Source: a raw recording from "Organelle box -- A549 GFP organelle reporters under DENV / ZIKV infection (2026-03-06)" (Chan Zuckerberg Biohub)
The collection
Live human lung adenocarcinoma A549 cells, each well carrying one GFP-tagged organelle marker, were imaged in 3D every 6 h on a spinning-disk confocal under four conditions: two uninfected replicate wells, Dengue virus and Zika virus. For this marker there are 18 uninfected, 9 Dengue and 9 Zika fields.

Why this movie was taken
It is one uninfected control field (well B5), a comparison for the infected wells; it was not chosen for any event. Left: GFP-tagged ATP1B3, a plasma membrane marker, as a maximum projection that may not span the full cell depth, shown with gamma 0.7 and fixed contrast; the brightest parts can saturate. Right: label-free phase of the same field, one plane. No infection or nuclear channel is shown. Scale 0.353 µm per pixel. Four frames, at 0, 6, 12 and 18 h after the first frame; in the infected wells filming began a few hours after virus was added. Cells can move, divide or detach unseen between frames. Bleaching, drift and focus are uncorrected. Fields of one well may overlap and are not independent replicates.

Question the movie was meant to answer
Without virus, what do the cells and the ATP1B3 signal look like over 18 h, and what, if anything, changes in cell shape, number, coverage or GFP distribution?

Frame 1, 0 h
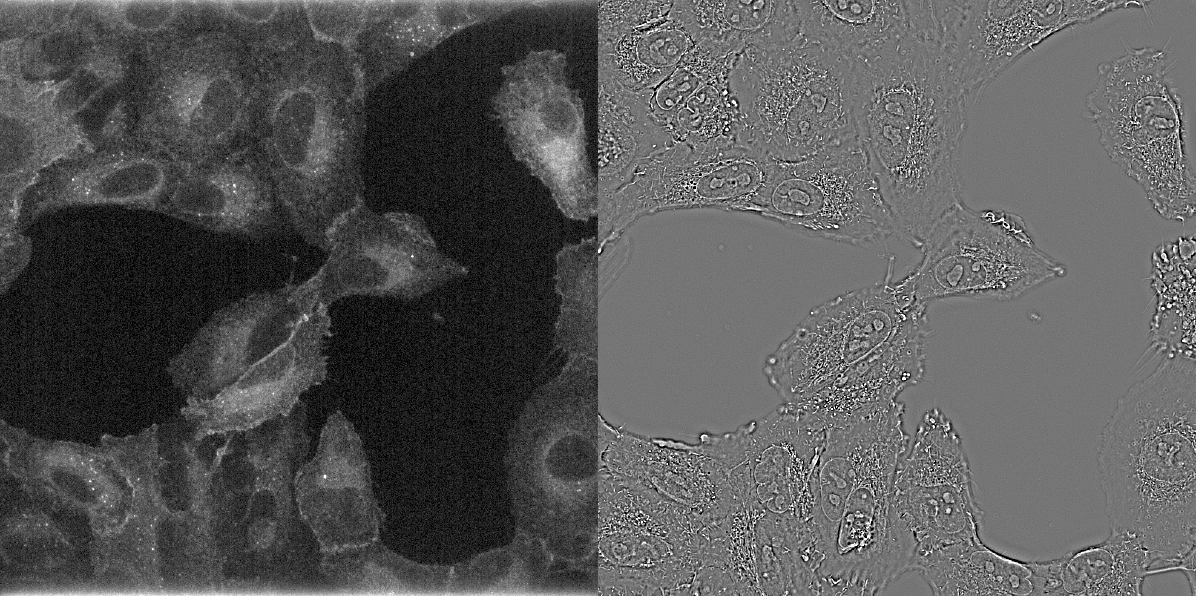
These A549 cells are lung epithelial-type tumour cells that spread, crawl, divide and adhere into a patchy sheet. Their GFP-tagged ATP1B3 is the β3 subunit of the Na⁺/K⁺-ATPase, the pump that exports three Na⁺ for two K⁺ per ATP. From other work, β subunits join the catalytic α subunit in the ER, only assembled complexes leave it (PMC8192048), and they then pass through the Golgi to the plasma membrane, with some recycling through endosomes. Dengue and Zika remodel the ER and exploit secretory traffic, so this virus-free well shows what growth, migration and imaging alone do to the marker.

At 0 h the cells form two subconfluent islands linked by a narrow bridge of cells, with a lone bright cell and others beyond the right-hand gap; roughly 38% of the substrate is bare. They look healthy: most are flat, with clear nuclei and nucleoli in phase, and irregular, spiky free margins suggest active protrusion or retraction. ATP1B3 outlines cell edges, most sharply along the contact between two bridge cells, where two apposed membranes, perhaps standing upright, would add signal. Over any larger area it is brightest beside the nucleus of the lone cell, and a few other cells carry a similar, fainter one-sided patch. It also forms a perinuclear haze, rims some nuclei and marks small puncta, probably ER/Golgi cargo and endosomes or lysosomes; projected surface membrane adds to the haze. Brightness differs between neighbours, probably reflecting unequal expression and cell thickness. A few compact, granular cells could be rounding, newly divided or stressed; one frame cannot say which.

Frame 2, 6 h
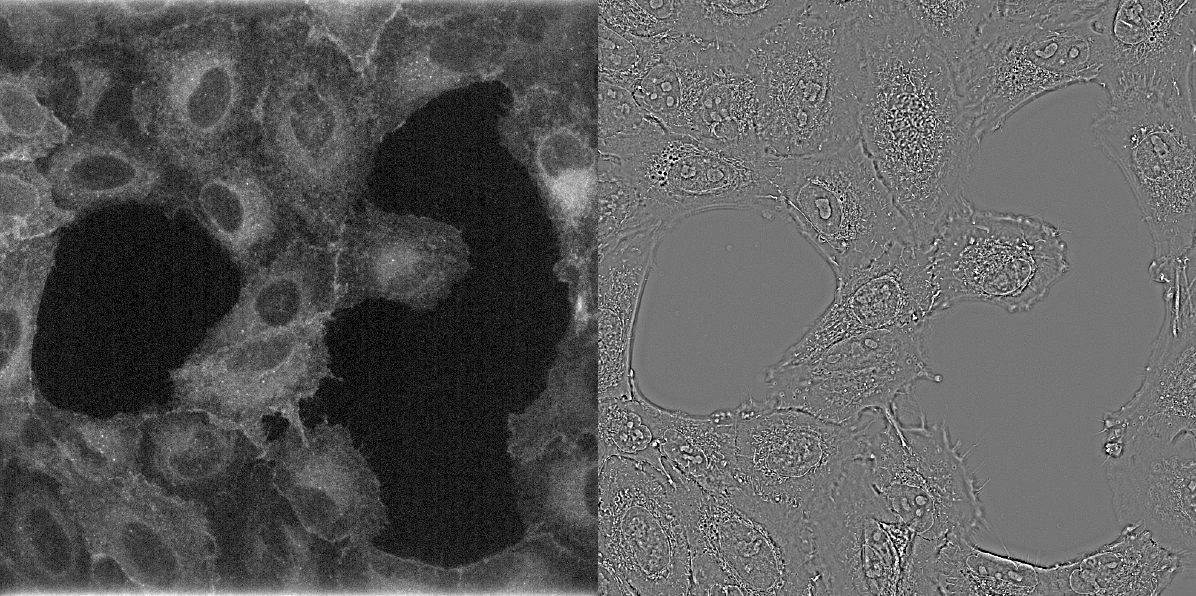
The cells are closing the bare gaps by spreading and crawling, and coverage rises clearly. The narrow bridge has become a broad band as an upper-island cell advanced against the bridge pair. Cells now line the left gap's formerly open side, and the lone cell at upper right has joined neighbours. Immigration from outside the field or unseen division could contribute; no mitotic figure is evident.

The outermost bridge cell has changed from pointed to broad, with a ruffled margin, as expected of a spreading lamella, probably driven by Rac and Arp2/3 actin assembly. Several gap-facing cells instead have smooth, concave edges, which suggests tension from contractile actin bundles between adhesions.

ATP1B3 still marks edges, nuclear surrounds and perinuclear haze. Its bright line between the bridge pair has weakened, while a line marks the outer bridge cell's contact, so junctional brightness changes with cell arrangement. Puncta look less conspicuous, perhaps through altered trafficking, but focus or bleaching could do this. No widespread rounding appears.

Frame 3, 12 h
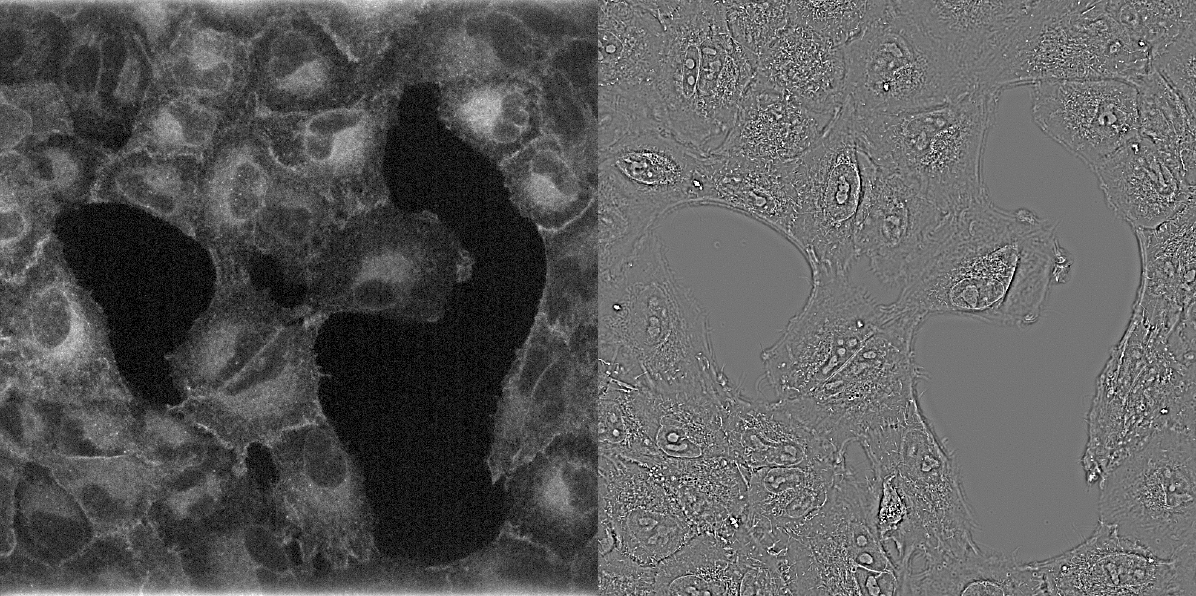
The cells keep filling bare substrate, unevenly. The left gap has lost about 40% of its area, chiefly because the cell on its left-lower side spread inward. The right gap has lost only about 15%, mostly as the right-hand cells spread inward and narrowed its upper arm, while its margin on the bridge side moved both ways. The outermost bridge cell's tip has hardly advanced; its ruffled margin is now mostly smooth, with a small blebby remnant, suggesting that protrusion has given way to tension.

In what looks like the same bridge pair, elongated nuclei now flank a straight but dimmer ATP1B3 line than at 0 h, so the weakening at 6 h was at least partly reversible: the contact probably straightened, stacking two membranes along the viewing axis.

More cells now show a compact ATP1B3 patch beside the nucleus, as a few did from the start. This could be Golgi or recycling cargo, or cells thickening as they crowd; a focus shift could also contribute. The upper sheet holds more, smaller cell profiles. Beside the right gap, where one cell with an intense perinuclear patch stood at 6 h, two such cells now adjoin, one with a clearly lobed nucleus; an unseen division would explain this, but an arriving neighbour could too, and no clear mitotic figure is visible. Most cells remain flat and attached.

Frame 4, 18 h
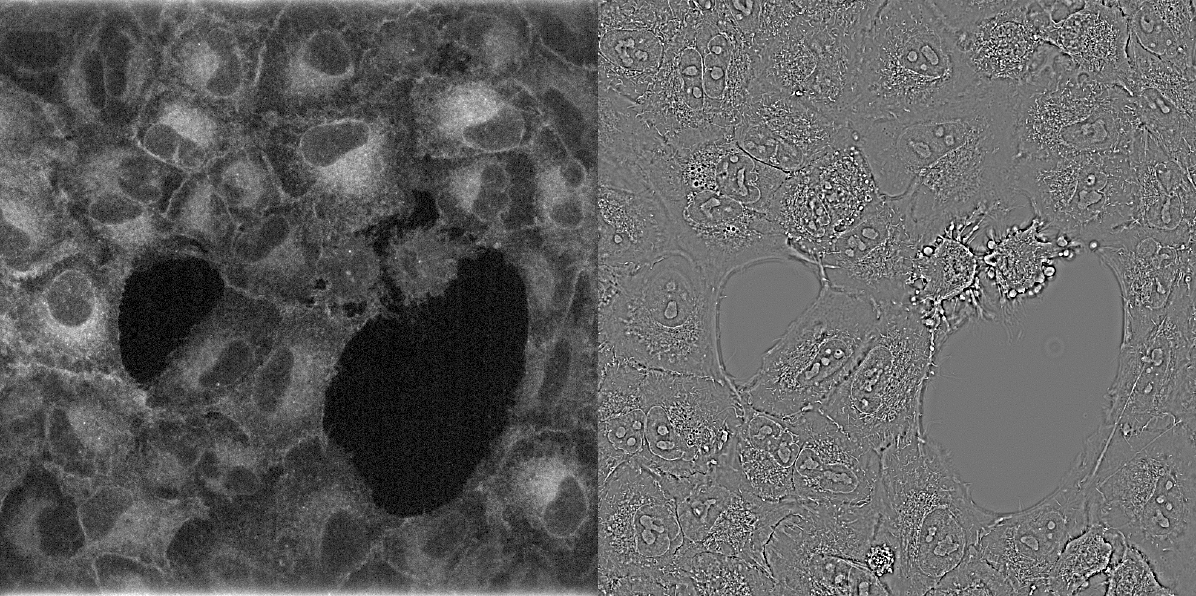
The cells have closed part of the sheet by bringing facing margins together, though about 13–14% of the substrate is still bare. Lamellae from the upper and right-hand islands now meet across the upper arm of the right gap, leaving only small slits, and cells at its lower end have also advanced. The middle of that gap has barely narrowed, leaving a hole about 75 by 95 µm, while the left gap has again lost more than half its area. Both remaining holes are rounded and smooth-edged in phase, consistent with tension along their rims, perhaps from actomyosin cables, alongside crawling; in other epithelia such cables are strongest at concave edges (PMC4510701).

Where the flat outer bridge cell lay, two similar-sized, compact, blebbing cells now sit side by side. They are probably its daughters just after an unseen division: thin spikes around them resemble retraction fibres, along which daughters respread into the mother's footprint (PMC7614879). Stressed or dying neighbours could look similar, and no mitotic figure was captured. Their ATP1B3 is diffuse with a few puncta, and small voids at their margins suggest the parent pulled back as it rounded. A second adjacent pair of compact, granular cells with little blebbing, in the upper-right sheet, may be daughters at a later stage of respreading.

The bridge pair's ATP1B3 line is fainter again as their nuclei broadened and separated, consistent with a geometric cause. Perinuclear patches are more numerous and nuclear rims persist, without general dimming, so these patterns arise without virus.

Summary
A549 cells form a sheet by adhering, spreading, crawling and dividing. They ship ATP1B3, a Na⁺/K⁺-ATPase β subunit, through the secretory pathway to the surface (known from other work). At 0 h two islands were joined by a narrow bridge of cells, leaving about 38% of the substrate bare. By 6 h cells had spread and moved inward, and bare substrate had fallen to about 30%. By 12 h it was about 25%, and more cells carried a compact perinuclear ATP1B3 patch. By 18 h it was 13–14%: the upper and right-hand islands met across the upper arm of the right gap, and two rounded holes remained, the larger about 75 by 95 µm. The outer bridge cell went from pointed (0 h) to ruffled (6 h) to smoother-edged (12 h). At 18 h two compact, blebbing cells occupied its place, probably its daughters, and a second compact pair lay in the upper-right sheet. ATP1B3 marked cell edges throughout, but one contact line was sharp at 0 h, weak at 6 h, partly restored at 12 h and faint at 18 h as the cells rearranged.

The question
The movie answers partly. Without virus, most cells stay flat and attached, while coverage rises at every step, from about 62% to 86%. Nuclear profiles go from roughly 30 to more than 40 by eye; paired cells point to division, but immigration cannot be excluded. ATP1B3 keeps its edge, nuclear-rim and perinuclear pattern without general dimming; strong puncta are most frequent at 0 h, and bright perinuclear patches, present in a few cells from the start, become more numerous by 12 and 18 h. Two other uninfected fields, one from each well, also gain coverage and end with more bright patches. Focus, projection and bleaching prevent a firm claim about ATP1B3 amount or trafficking. Blebbing and perinuclear patches therefore occur without virus and are not by themselves infection signs. These fields cannot give the baseline frequency; the remaining controls are needed.

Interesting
1. ATP1B3 is concentrated on one side of a few nuclei at 0 h and of many more by 12 and 18 h. This may be Golgi or recycling cargo gathering as cells crowd, or thicker cytoplasm adding signal. The pattern is clear, its cause uncertain. Golgi and Rab11 co-labelling with full z-stacks, at several plating densities, would separate these.

2. Gap edges are smooth and concave in places from 0 h, and both holes are rounded by 18 h, suggesting a contractile rim working with crawling, as shown in other epithelial gaps (PMC4510701). Yet the middle of the larger hole barely narrowed from 12 to 18 h. I am moderately confident of tension, less of a continuous actomyosin cable. Live actin and myosin imaging, laser cuts of the rim, and separate myosin and Arp2/3 inhibition would test it.

3. Several cells show lobed or paired nuclear profiles, clearest at 12 and 18 h in the upper sheet, but one is visible in the lower sheet at 0 h and similar nuclei appear in other uninfected fields. They may be part of this culture's background, from faulty mitosis or deformation, though overlapping cells could mimic this. Confidence in the cause is low. A DNA and lamin label, with imaging every 5–10 minutes, would show whether they follow abnormal division and would also confirm the suspected daughter pairs.

